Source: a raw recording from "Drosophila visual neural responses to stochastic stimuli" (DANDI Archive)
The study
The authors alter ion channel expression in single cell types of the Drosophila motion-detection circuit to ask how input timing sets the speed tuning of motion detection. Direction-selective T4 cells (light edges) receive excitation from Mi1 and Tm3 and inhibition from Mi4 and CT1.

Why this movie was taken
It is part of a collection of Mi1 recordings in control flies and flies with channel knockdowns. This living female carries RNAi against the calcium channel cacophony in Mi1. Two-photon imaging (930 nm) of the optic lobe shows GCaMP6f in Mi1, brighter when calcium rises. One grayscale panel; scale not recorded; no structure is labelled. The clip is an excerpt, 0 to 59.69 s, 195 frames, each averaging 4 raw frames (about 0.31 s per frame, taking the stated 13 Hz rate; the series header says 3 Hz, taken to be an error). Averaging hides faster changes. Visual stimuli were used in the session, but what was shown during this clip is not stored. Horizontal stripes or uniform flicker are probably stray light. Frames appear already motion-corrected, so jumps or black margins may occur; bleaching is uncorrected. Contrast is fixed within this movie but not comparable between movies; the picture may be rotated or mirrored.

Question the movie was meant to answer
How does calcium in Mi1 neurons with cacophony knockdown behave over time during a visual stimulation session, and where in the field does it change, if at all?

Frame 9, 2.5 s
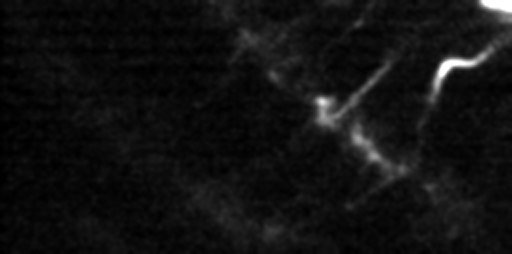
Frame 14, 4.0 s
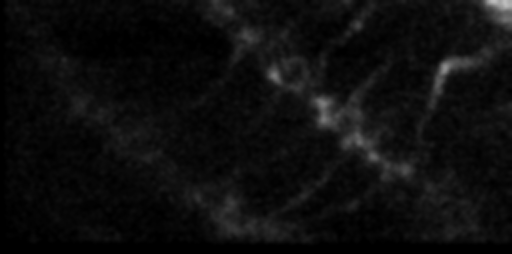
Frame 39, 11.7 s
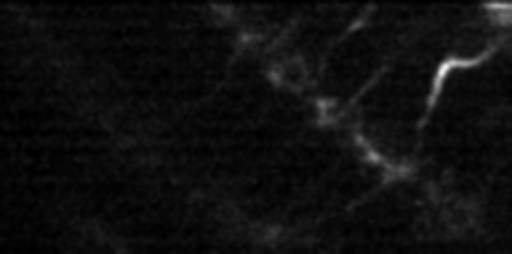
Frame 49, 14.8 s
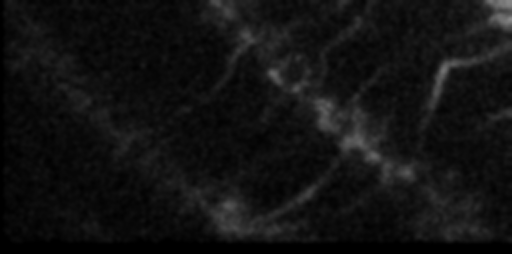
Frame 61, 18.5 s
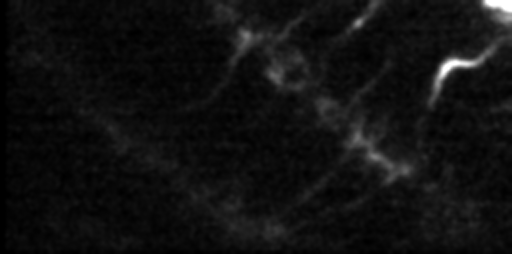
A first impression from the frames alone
Tissue displacement and deep-band loss follow the 10 s stripe cycle, so the stimulus may be moving the brain. Frames: the deep band and middle axon are visible after stripes stop (4.0-8.3, 13.5-15.1, 23.7-25.5, 33.8-37.8, 44-45.5, 55-57 s) and weak once stripes are established. Correction margins and a second neurite beside the soma mostly belong to the stripe-free state. The cells stay in nearly the same place in the corrected picture while the margins change, which suggests real displacement rather than stripes misleading the registration. Inference: a shift lasting several seconds suggests light-evoked posture change, head muscle activity or a retinal muscle pull, any of which would mimic an inverted calcium response in the T4-contacting layer. Lower calcium during stripes, or registration partly biased by stray light, are alternatives. If real, this would affect any stimulus-locked average from this fly.

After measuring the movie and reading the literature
Fly's brain shifts with the stimulus cycle
In one minute from one fly, the imaged brain tissue sat a few pixels away from its usual place in all six stripe-free periods (probably the gaps between stimuli) and mostly returned when the stripes came back, while one nerve cell and its deep ending brightened and dimmed roughly in step; the shift is real, but what moves the tissue and whether the shift causes the brightness change are untested.

Mi1 neurons carry signals about brightening to the deep medulla layer where T4 cells read them. The first reader suspected that in this cacophony-knockdown fly the brain moves with the stimulus and fakes a deep-layer response. The movement is real; the rest is not settled. No structural channel, film of the fly, stimulus record or stored shifts exist here, so cause and mechanism are untested.

Stray-light stripes, taken to mark the stimulus, cycle every 10.0 s. In 6 of 6 stripe-free periods the tissue sat 5.9-10.2 px from its usual place, against -0.3 to 3.4 px in the six longer stripe periods; the final 1.5 s stripe period, at 6.1 px, overlaps. Random-phase surrogates give p=0.0004. Landmarks stay nearly put in the corrected picture, and adding stripes to stripe-free frames shifts registration by at most 0.2 px, so the correction followed moving tissue. Frame averaging and contrast cannot produce this, though a one-minute excerpt cannot show that it persists.

The locking is loose. The tissue moved 0.6 and 1.2 s before the stripes stopped in two cycles, 1.9 s late in another, and once returned early. A direct reaction to stripe offset therefore does not explain all cycles; a slow rhythm entrained by the stimulus is possible. One of five other movies, a control, shows a clear smaller shift (2.9 px, p=0.004, noisy tracking), one a borderline shift, three none. The claim covers this fly and perhaps one control, not knockdown flies in general.

The deep terminal is brighter in 6 of 6 stripe-free periods than in any stripe period. The difference map shows mainly one cell brightening along arbor, axon and terminal while neighbours dim. The claimed second neurite is not confirmed (21.0 vs 19.6).

Does movement cause the brightness? When the two came apart, brightness followed movement twice (near 49-50 and 53-55 s) and stripe timing twice (23 and 33 s). Held-out fits are equal (R2 0.46 and 0.47) and slightly better together (0.55). Unchanged axon width and soma shape favour a calcium change but do not exclude a focus shift. I favour a mixture, at 55%.

Retinal muscles and visually driven eye movements in flies (PMC10103069) and false signals from tissue motion (PMC7318612) are known. What is left is one well-measured instance of a known nuisance. The source paper could not be read. Inference: averages locked to stimulus onset or offset in this fly need a structural control.

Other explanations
Stripe-biased registration: <3%; synthetic stripes shift my registration by <=0.2 px. The authors' own algorithm could not be run, but its output keeps landmarks aligned.
Spontaneous or entrained slow movement that only happens to align: about 10%; supported by early onsets at 23 and 33 s and the early return at 46 s, opposed by 6 of 6 epochs and p=0.0004.
Instrument or stage motion tied to the stimulus: about 5%; opposed by absence in three other flies with the same imaging and by cycle-to-cycle irregularity.
Pure calcium change, displacement incidental: about 30% for the brightness part; fits the one-cell pattern (arbor, axon and terminal together, neighbours opposite), unchanged widths, and the 23 and 33 s events; does not explain 53-55 s well.
Pure axial shift: about 15%; an in-plane axon can dim without widening, so width cannot exclude it, but the unchanged ring argues against a large one.
Retinal muscle, head or proboscis muscle, or posture: not separable here.

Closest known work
Nearest: PMC10103069 (opened). Drosophila retinal muscles insert on the orbital ridge, which (described for houseflies) surrounds the retina and part of the optic lobes; head-fixed flies make visually evoked and spontaneous retinal movements, with drift and larger saccades in the dark. Same: eye tissue moves with visual state. Differs: no several-second displacement of the medulla under two-photon imaging in the passages read.
PMC7318612 (opened): z-motion in awake mouse imaging raises some synapses and lowers others and creates false signals; same artefact class, other animal, locomotion-driven.
PMC9651947 (opened): fly glomeruli imaged with a red structural protein to correct and exclude brain motion; same concern, no such shift described in the passages read.
PMC8944591 (opened): light-evoked photoreceptor movements starting in <10 ms in the retina; not a several-second medulla shift.
Left as new: only the instance itself, a roughly 10 s cycle of sideways medulla displacement in one fly of this dataset, with a weaker case in one control.

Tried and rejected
Circular-shift test: uninformative for two periodic signals; replaced by random-phase surrogates. Stripe row phase as an independent readout of raw shift: wandered between frames, unusable. Axon width as a focus test: unchanged but not decisive. The 11 successive off-on differences share epochs and are not independent, so the count is now 6 epochs. Correlation lags were too coarse; edge timing per transition was added. The 46-48 s stripe-free episode is globally dim (0.85) and was dropped as evidence; 53-55 s is not (0.98).
DATA HANDLING: averaging 4 raw frames (0.31 s) blurs edges but cannot make a 10 s shift; fixed contrast, 1 px smoothing and projection (single plane, none) cannot move margins. Motion correction creates the margins but not the underlying movement. The 60 s excerpt is 780 of 11,576 raw frames, so whether the coupling persists, and whether this minute is typical, cannot be told.

